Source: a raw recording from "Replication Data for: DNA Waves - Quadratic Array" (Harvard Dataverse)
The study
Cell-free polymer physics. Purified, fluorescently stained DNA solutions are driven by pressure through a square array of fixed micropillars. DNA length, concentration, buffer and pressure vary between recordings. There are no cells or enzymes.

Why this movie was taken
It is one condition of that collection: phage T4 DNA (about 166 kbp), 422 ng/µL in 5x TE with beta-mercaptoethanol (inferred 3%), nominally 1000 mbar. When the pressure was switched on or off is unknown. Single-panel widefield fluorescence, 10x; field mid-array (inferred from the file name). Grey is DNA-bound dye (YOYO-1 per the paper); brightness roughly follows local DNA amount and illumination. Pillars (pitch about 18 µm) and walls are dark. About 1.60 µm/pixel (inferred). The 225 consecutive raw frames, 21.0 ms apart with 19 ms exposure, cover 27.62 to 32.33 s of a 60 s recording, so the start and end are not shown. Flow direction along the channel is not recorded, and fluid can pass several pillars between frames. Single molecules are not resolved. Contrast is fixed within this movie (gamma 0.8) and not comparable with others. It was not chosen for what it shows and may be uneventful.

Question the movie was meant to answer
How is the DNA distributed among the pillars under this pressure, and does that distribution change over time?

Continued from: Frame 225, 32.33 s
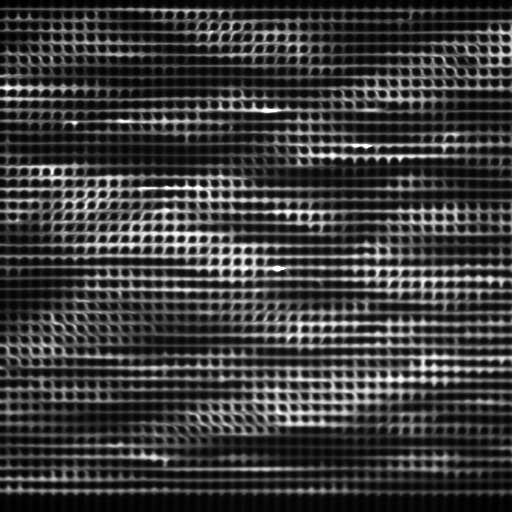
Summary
Crowded T4 DNA coils, probably entangled and viscoelastic, move through fixed pillars in two interchanging states: thin lanes between pillar rows, and patches where DNA also bridges the spaces between successive pillars. From the first frame (27.62 s) the DNA is uneven. Patches travel toward one end of the channel, often at 0.2 to 0.5 mm/s, but they stall, tilt, merge and fade. Dense clumps, probably entangled bundles, repeatedly catch on pillars, stretch and slip free. One tangle is reeled around its pillars and releases by 28.73 s, catches again by 28.94 s, crumples by 29.22 s, releases by 29.72 s, folds by 29.95 s and leaves view by 30.65 s. A second folds by 29.95 s, then its front reaches nearly 3 mm/s by 30.31 s. From about 31.2 s the whole field loses about a fifth of its DNA signal, reaching a minimum near 31.67 s that passes from upstream to downstream, and by 32.29 s it has refilled. Meanwhile one patch is pinned (31.53 to 31.74 s) and loosens by 32.04 s, and lanes feed a new dense band (31.85 to 32.29 s). Elastic tension probably couples these events, but it was not measured.

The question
The movie answers this clearly for the 4.7 s shown, and only partly for the whole run. DNA is spread unevenly, as lanes, bridged patches leaning either way, DNA-poor pockets and a few dense clumps; 27.62, 28.73, 29.95, 30.96 and 32.33 s all show this, with a different arrangement each time. The distribution changes within tenths of a second (the pattern has little left in common with itself after about 0.4 s) and never settles; even the total DNA in view rises and falls (31.2 to 32.3 s). Brightness only roughly follows DNA amount, so I cannot give concentrations. In a companion recording of the same DNA (0 to 1500 mbar), unmoving DNA was nearly even and became two to three times more uneven once it flowed, so flow probably makes the pattern. Pressure timing is unknown here, so its onset and pressure dependence cannot be judged from this movie.

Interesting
First, clumps often release after one arm drains (28.50 to 28.73 s, 29.38 to 29.72 s, 30.40 to 30.65 s), as in rope-over-pulley unhooking. I am fairly confident of the sequence, less of the cause: one clump lost its side bead by 32.16 s yet stayed held. Tracking arm lengths and release times across many clumps, at several DNA lengths, would test it.

Second, DNA runs fast along lanes and slows in bridged regions (30.40, 32.29 s), perhaps because bridging chains resist flow. Across the movie, frame-to-frame DNA motion has a median near 0.4 mm/s where bridges are fewest and 0.15 mm/s where they are densest. Confidence is moderate, since the contrast shrinks over longer time steps and sideways losses can mimic slowing. Tracer beads with faster imaging would separate liquid speed from DNA speed.

Third, bridges change lean while their patch stays put (28.29, 31.74 s), and poor wedges open between opposite leans. On average, strongly leaning patches also drift sideways the way they lean, at roughly a tenth of their forward speed or less, so lean probably does report tilted flow. Other square pillar arrays show DNA waves whose local flow switches between left and right [PMC10893274]. Elastic instability as the cause remains a guess of moderate confidence; bead velocimetry while varying pressure, concentration and DNA length would test it.

